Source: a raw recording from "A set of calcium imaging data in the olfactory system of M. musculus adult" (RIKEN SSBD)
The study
The authors use in vivo two-photon GCaMP imaging in adult mice to compare activity during nasal airflow (natural breathing, artificial sniffing or continuous flow) and during odors, in sensory neuron cell bodies, their axon terminals in glomeruli, and mitral/tufted cells.

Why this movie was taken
It is one of a series of short scans of the dorsal olfactory bulb, with no odor listed. The mouse is anesthetized; GCaMP3 (brighter when calcium rises) reports mitral/tufted cell dendrites in glomeruli. Both panels show the same 509 x 56 µm strip. Top: gray fluorescence, lightly smoothed, fixed contrast. Bottom: dF/F against the mean of the whole movie, 5 µm blur: black no change, red +12%, yellow +32%, white +60% or more, blue -10%, cyan -20%. Because the baseline is the movie's own mean, blue means below average, not necessarily inhibition, and steady activity is invisible. Detector offset was not subtracted; motion and bleaching were not corrected. 120 frames, 0.061 s apart, 0.0 to 7.3 s. Sniff times and the airflow condition are unknown; no individual structure is labeled. The recording was not chosen for its content and may be uneventful.

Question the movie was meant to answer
Without a listed odor, does calcium in mitral/tufted cell dendrites change over time, and if so where and with what timing?

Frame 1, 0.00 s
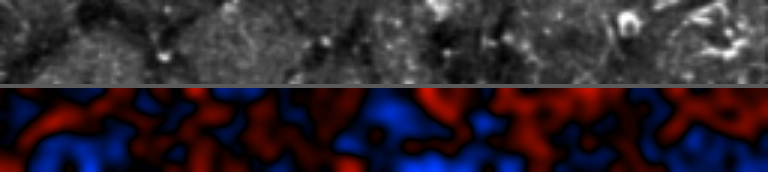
The strip crosses the glomerular layer of the olfactory bulb, where sensory axons carrying the same odorant receptor converge onto the apical dendritic tufts of mitral and tufted cells. The axons release glutamate, and local juxtaglomerular interneurons shape both that release and the dendrites' response. Dendritic depolarization lets in calcium, which brightens GCaMP3. In other work, airflow alone can drive this circuit, because many olfactory sensory neurons also respond to mechanical force, so sniffing can impose a rhythm without odor. The recording asks whether such changes appear here, and whether glomeruli share them.

The dendritic tufts form several rounded, finely textured neuropil domains, probably individual glomeruli, separated by dim gaps that likely hold unlabeled juxtaglomerular cells and vessels. One domain contains a tangle of brighter, thick dendritic branches; beside it, a compact ring-like profile could be a tufted cell body with GCaMP excluded from its nucleus. Brightness here reflects expression as well as calcium, so these structures need not be more active.

Calcium shows no clear glomerulus-wide activation yet: deviations of roughly 10% either way form small patches that mostly ignore glomerular borders. At this single moment, photon noise or slight tissue motion could explain most of them, and the sniff phase is unknown.

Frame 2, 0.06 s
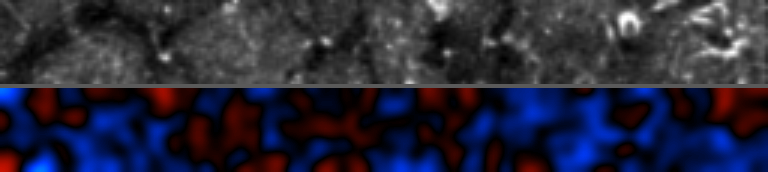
The mitral/tufted dendrites show no build-up of calcium over this 61 ms step, but one tuft domain dims as a unit. The fine neuropil beside the ring-like profile goes from about 5% above its mean to 7% below it, across nearly the whole domain, while the coarsely mottled and large rounded domains change by only 1-2%.

Elsewhere the small patches reshuffle and cross glomerular borders, as photon noise would. The dimming of the fine neuropil is too large and too evenly spread for noise alone, so that domain may be at the end of a calcium rise that began before the recording, or may have moved slightly with breathing or heartbeat. Its speed alone does not decide: in other work GCaMP3 fluorescence falls by half in roughly 130 ms at body temperature once calcium is removed (off rate about 5 per second; PMC4630588), so a partial fall in one frame is fast but possible. Below-average signal does not show inhibition.

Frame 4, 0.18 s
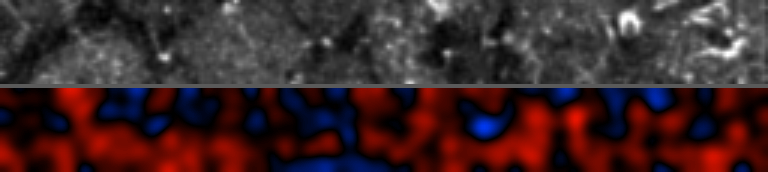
The dendritic tufts may be starting a shared calcium rise, but only in some domains so far. Averaged over each domain, GCaMP3 in the fine neuropil beside the ring-like profile and in the rounded domain at the strip's far end climbs from about 3% below the mean to 8% above it within 61 ms. The mottled and thick-dendrite domains gain less, and the large rounded domain stays level, about 3% up. GCaMP3 can brighten this quickly, so a near-synchronous volley of sensory input, perhaps from a sniff, is possible.

The rise looks stronger along one side of the strip and crosses some dim gaps. Slight tissue movement could do this, but so could the scan itself: rows are probably recorded one after another, so a fast rise would appear first in the rows scanned last. A calcium response should persist and build within the tuft domains over the next frames.

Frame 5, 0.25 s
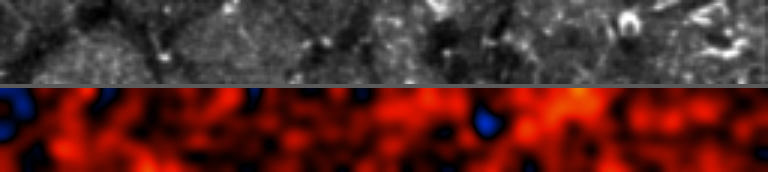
The mitral/tufted dendrites now probably share a real calcium rise, because the increase seen 61 ms ago has persisted and grown instead of reshuffling. GCaMP3 is above its mean along nearly the whole strip, no longer mainly along one side. It is strongest, about 20%, in the dim, finely branched neuropil beside the ring-like profile, while other tuft domains rise more modestly and unevenly.

Most of the few remaining below-average spots lie in dim gaps between tufts, as expected if the signal comes from dendrites, although other gaps brighten too, perhaps from out-of-focus neuropil. The fine branches hold their positions, which weakens sideways movement as the cause; a focus shift remains possible.

Near-synchronous glutamate release from sensory axons, perhaps driven by airflow, could depolarize many tufts together, with tufted cells and local circuits setting each one's gain. Without sniff timing, that link is a guess; a slow, GCaMP3-like decay would support calcium.

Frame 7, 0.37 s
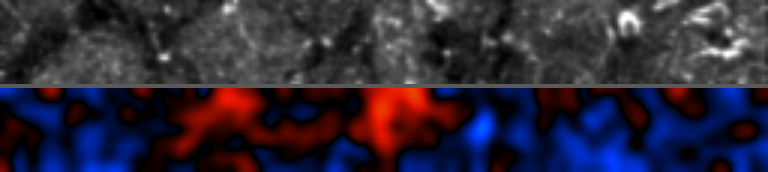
The tuft domains that brightened together now let go at different speeds, which suggests glomerulus-specific calcium rather than one movement of the tissue. The coarsely mottled domain peaks about 13% up on average at 0.31 s and is still nearly 10% up at 0.37 s; the large rounded domain on its far side from the ring-like profile stays about 5% up. Receptor-specific axons and different local inhibition could keep some tufts depolarized longer than others under the same airflow.

The fine neuropil beside the ring-like profile instead falls from about 17% above its mean to 4% below in 120 ms, and the rounded domain at the strip's far end falls much the same. That is near the fast limit for GCaMP3, which loses about half its signal in 130 ms at body temperature once calcium is gone (PMC4630588), so a brief, well-cleared calcium pulse could do it if much of the resting signal depends on calcium. A focus shift could also contribute, but it would have to spare the neighbouring domains.

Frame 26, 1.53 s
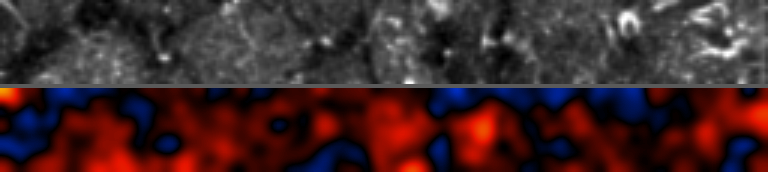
Two tuft domains are cycling in a regular rhythm while others are not, so dendritic calcium is probably being driven glomerulus by glomerulus. The fine neuropil beside the ring-like profile peaks about 13-16% up at 0.61, 0.92 and 1.29 s and dips below its mean between peaks. The rounded domain at the strip's far end follows nearly in step, with peaks at 0.55, 0.92, 1.23 and 1.53 s. An interval near 0.33 s suits breathing under anesthesia, which in other work runs at 2-4 Hz and drives the olfactory bulb without odor (PMC7378796).

The mottled domain does not follow each cycle. It faded gradually from 0.31 s to about 6% below its mean by 0.74 s, as slow GCaMP3 decay would, stayed low at 1.35 s while its neighbours were up, then rose about 19% between 1.41 and 1.53 s. The large rounded domain is only weakly up from 1.29 s.

The upright arm of a branched process in the dim gap climbs from 1.0 s and is about 30% up by 1.53 s. The arm beside it and two adjacent bright profiles change by less than 5%, so local calcium entry fits better than displacement. A process at the strip's far edge also brightens, but movement there cannot be checked.

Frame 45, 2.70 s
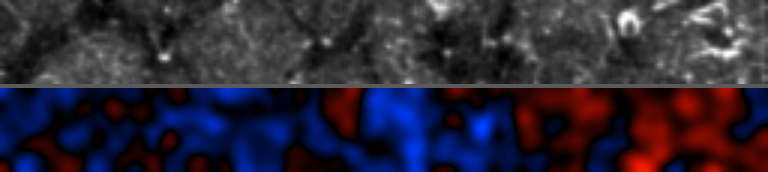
Each tuft domain keeps its own calcium pattern through this interval. The fine neuropil beside the ring-like profile continues its steady cycle, peaking 11-14% up at 1.59, 1.96, 2.33 and 2.64 s, and the rounded far-end domain cycles with it. The mottled domain peaks about 13% up at 1.59 s, dims, rises once more to 8% at 1.96 s, then settles about 4-9% below its mean from 2.27 to 2.70 s while its neighbours swing. Slow calcium decay after weak input could explain that lower state; it does not demonstrate inhibition.

The large rounded domain brightens by itself at 2.09 s, about 9% up and filling much of its outline while most neighbours are below average. It brightens again to 7% at 2.33-2.39 s, just after or with a peak in the fine neuropil, and falls below its mean by 2.64 s. Movement of the whole tissue would not readily pick out one domain at a time, so glomerulus-specific input on some breaths is the better reading.

The upright arm in the dim gap fades from about 30% up to 20% below its mean by 2.3 s while the process beside it stays steady. That slow fall fits calcium leaving one dendrite.

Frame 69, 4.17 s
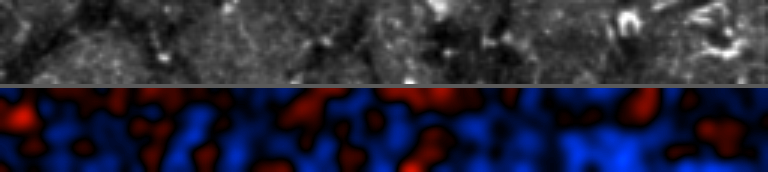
Two tuft domains now produce separate calcium transients, the clearest activity so far. The large rounded domain jumps from its mean to about 13% above it at 3.06 s, filling its outline to the edge while the fine neuropil and thick-dendrite domains do not rise, then fades over about 0.25 s. It is up again, 7-8%, from 3.37 to 3.50 s. The mottled domain rises to about 18% up at 3.43 s, while the fine neuropil is already falling. A quick rise, a slower fade at least in the rounded domain, and confinement to one glomerulus fit a burst of input to its mitral/tufted tufts better than tissue motion.

The fine neuropil beside the ring-like profile keeps cycling about every 0.34 s, with smaller peaks (5-9%) from 2.94 to 3.62 s and a larger one of about 11% at 3.98 s; the rounded far-end domain cycles with it. The mottled domain does not share the 3.98 s swing. The rhythm suits breathing under anesthesia and is too slow for a typical mouse heartbeat. Breathing moves tissue as well as air, but a movement that swings some glomeruli and leaves others flat would be unusual, so airflow-locked input is the likelier cause.

Each swing reaches one side of the strip first, as expected if rows are scanned successively.

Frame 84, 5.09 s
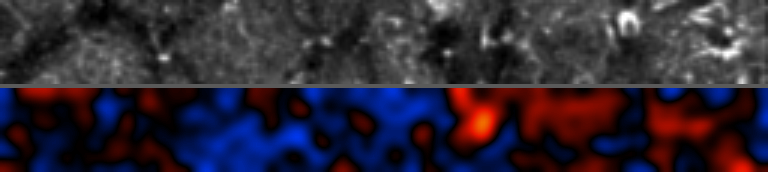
One dendritic process is filling with signal on its own, while the rhythmic domains go on cycling. In the dim gap beyond the mottled domain, the upright arm of the branched process climbs from about 16% below its mean at 4.48 s to nearly 20% above it by 4.72 s and about 35-40% by 5.0-5.1 s. It stays high even at 4.91 s, when nearly all neuropil dips. Its other arm, the two bright profiles beside it and a spot across the gap stay within about 5% of their means and do not move, so a shift of the tissue is unlikely. The arm looks taller because its fainter part becomes visible as it brightens. Slow calcium entry into one process fits best; the cell type is not labeled, though the reporter makes a mitral or tufted dendrite likely.

The fine neuropil beside the ring-like profile repeats its swing: about 11% up at 4.72 s, 13% down at 4.91 s, up again at 5.09 s, with the rounded far-end domain nearly in step. The large rounded domain stays about 5-8% below its mean and does not join; slow drift, bleaching or reduced input could explain that. The mottled domain rises only modestly, about 8% at 4.72 s.

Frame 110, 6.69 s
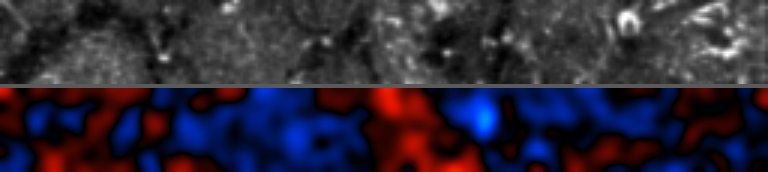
The mitral/tufted tufts beside the ring-like profile keep cycling at about 3 Hz, while the slow signal in the dim gap rises to its maximum and ends. The upright arm of the branched process peaks about 50% above its mean at 5.33 s, fades to 15% by 5.8 s and is below average from 5.9 s, while the profiles beside it stay level. A rise of nearly a second followed by a fall of about half a second resembles a slow calcium event in one process rather than a shift in the focal plane.

The fine neuropil peaks at 5.39, 5.70, 6.07 and 6.38 s. The rise toward the last peak is caught mid-scan: at 6.32 s the rows recorded first are still about 15% down and those recorded last about 13% up, with much of the change within some 12 ms. Such a steep onset is compatible with GCaMP3, whose rising phase is limited to roughly 19 per second (PMC4630588), only if input arrives abruptly; slight motion could sharpen the border.

The mottled domain joins only some cycles. It is about 8% up at 5.76 s, 5% at 6.38 s and 9% at 6.69 s, when the fine neuropil is still near or below its mean, and dips to 10% below between some peaks. Weak input that reaches its tufts on some breaths would do this.

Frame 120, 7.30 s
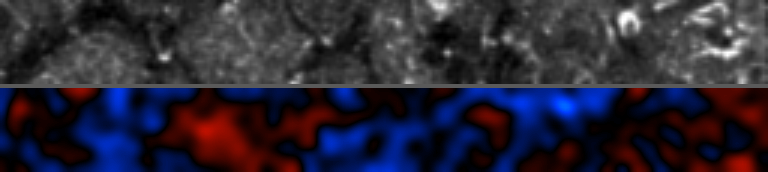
Three tuft domains end the recording with calcium rises on the same cycle but at different times, so input probably reaches these glomeruli with different delays. The mottled domain leads: it is already 10% up at 6.99 s, when the fine neuropil beside the ring-like profile is still 8% down, and peaks at about 17% at 7.05 s. The fine neuropil peaks at about 12% at 7.11 s. The large rounded domain is last, still 5% below its mean at 7.05 s and about 11% above it at 7.18 s, filling much of its outline while the mottled domain is falling; it remains about 6% up at 7.30 s. In other work, glomerular outputs follow inhalation with a range of latencies set by sensory input and local inhibition (PMC6597857).

The fine neuropil falls from 12% above its mean to 7% below in 120 ms, near the fast limit for GCaMP3, while the rounded domain stays up. One tissue movement would not easily raise domains in turn and release them separately, though a small change of focus cannot be excluded. The mottled domain is back below its mean by 7.24 s, so this was a single transient.

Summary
In the glomerular layer, sensory axons carrying one receptor release glutamate onto mitral/tufted dendritic tufts, while juxtaglomerular interneurons adjust the response. Calcium entering the depolarized dendrites brightens GCaMP3. Airflow alone can drive this pathway: in other work mitral/tufted cell signals follow breathing without odor (PMC3610170, PMC7378796).

Here the tuft domains behave individually. The fine neuropil beside the ring-like profile makes 21 swings from start to end, one every 0.34 s (2.9 Hz), with peaks of about 5-17%. The rounded domain at the strip's far end makes 21 as well, nearly in step, and the thick-dendrite domain follows weakly. The large rounded domain, lying between the rhythmic ones, shows almost none of this rhythm (under 1% amplitude against about 9%). It and the mottled domain instead brighten on some cycles: mottled about 13-18% up at 0.31, 1.59, 3.43 and 7.05 s, large rounded about 9-13% up at 2.09, 3.06 and 7.18 s. A single process in the dim gap has two slow rises, peaking about 30% up at 1.53 s and 50% up at 5.33 s.

No domain builds a sustained response. Troughs in the fine neuropil deepen from about 7% to 11% below the mean, and the whole strip dims by about 3%, consistent with some bleaching or drift.

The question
Yes, calcium in these dendrites very probably changes without a listed odor, and differently in each glomerulus. The rhythm stops at domain borders, neighbouring domains rise at separate times, and the dendrites stay in place, moving sideways by no more than about 0.5 µm. In another scan of the series, two glomeruli cycle at a common 2.8 Hz but about 70 ms apart, which one shared movement would not readily produce.

The falls in the fine neuropil, up to about 21% of the mean in 120 ms, are near the fast limit for GCaMP3, whose signal halves in roughly 130 ms at body temperature once calcium is gone (PMC4630588). They do not exclude calcium, but a small focus change could add to them, since depth was not monitored.

Breathing is the likely pacemaker, because anesthetized rodents breathe at 2-4 Hz (PMC7378796). With sniff times and airflow unknown, no timing relative to inhalation can be assigned, and airflow is not proved to be the cause.

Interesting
1. The 2.9 Hz rhythm fills some glomeruli and skips others. Their sensory axons may differ in how strongly airflow excites them, or tufted dendrites, which follow breathing more clearly than mitral cells in calcium imaging (PMC7378796), may contribute more to some. I am confident of the rhythm and its confinement, less so of its source. Recording respiration and blocking nasal airflow while breathing continues through a tracheal tube would test it.

2. The large rounded domain peaks after its neighbours at 3.06 and 7.18 s, in the latter cycle about 120 ms after the mottled domain. Its input could arrive later or meet different local inhibition. Confidence is moderate, because the transients are few. Averaging many inhalation-aligned cycles would show whether the delay is fixed.

3. The upright process in the dim gap brightens twice over about a second each time while profiles a few micrometres away stay level and in place. Slow calcium entry into one dendrite is likely, and it does not follow the breathing rhythm. Fast volumetric imaging with a structural label would identify the cell and rule out a local change of focus.

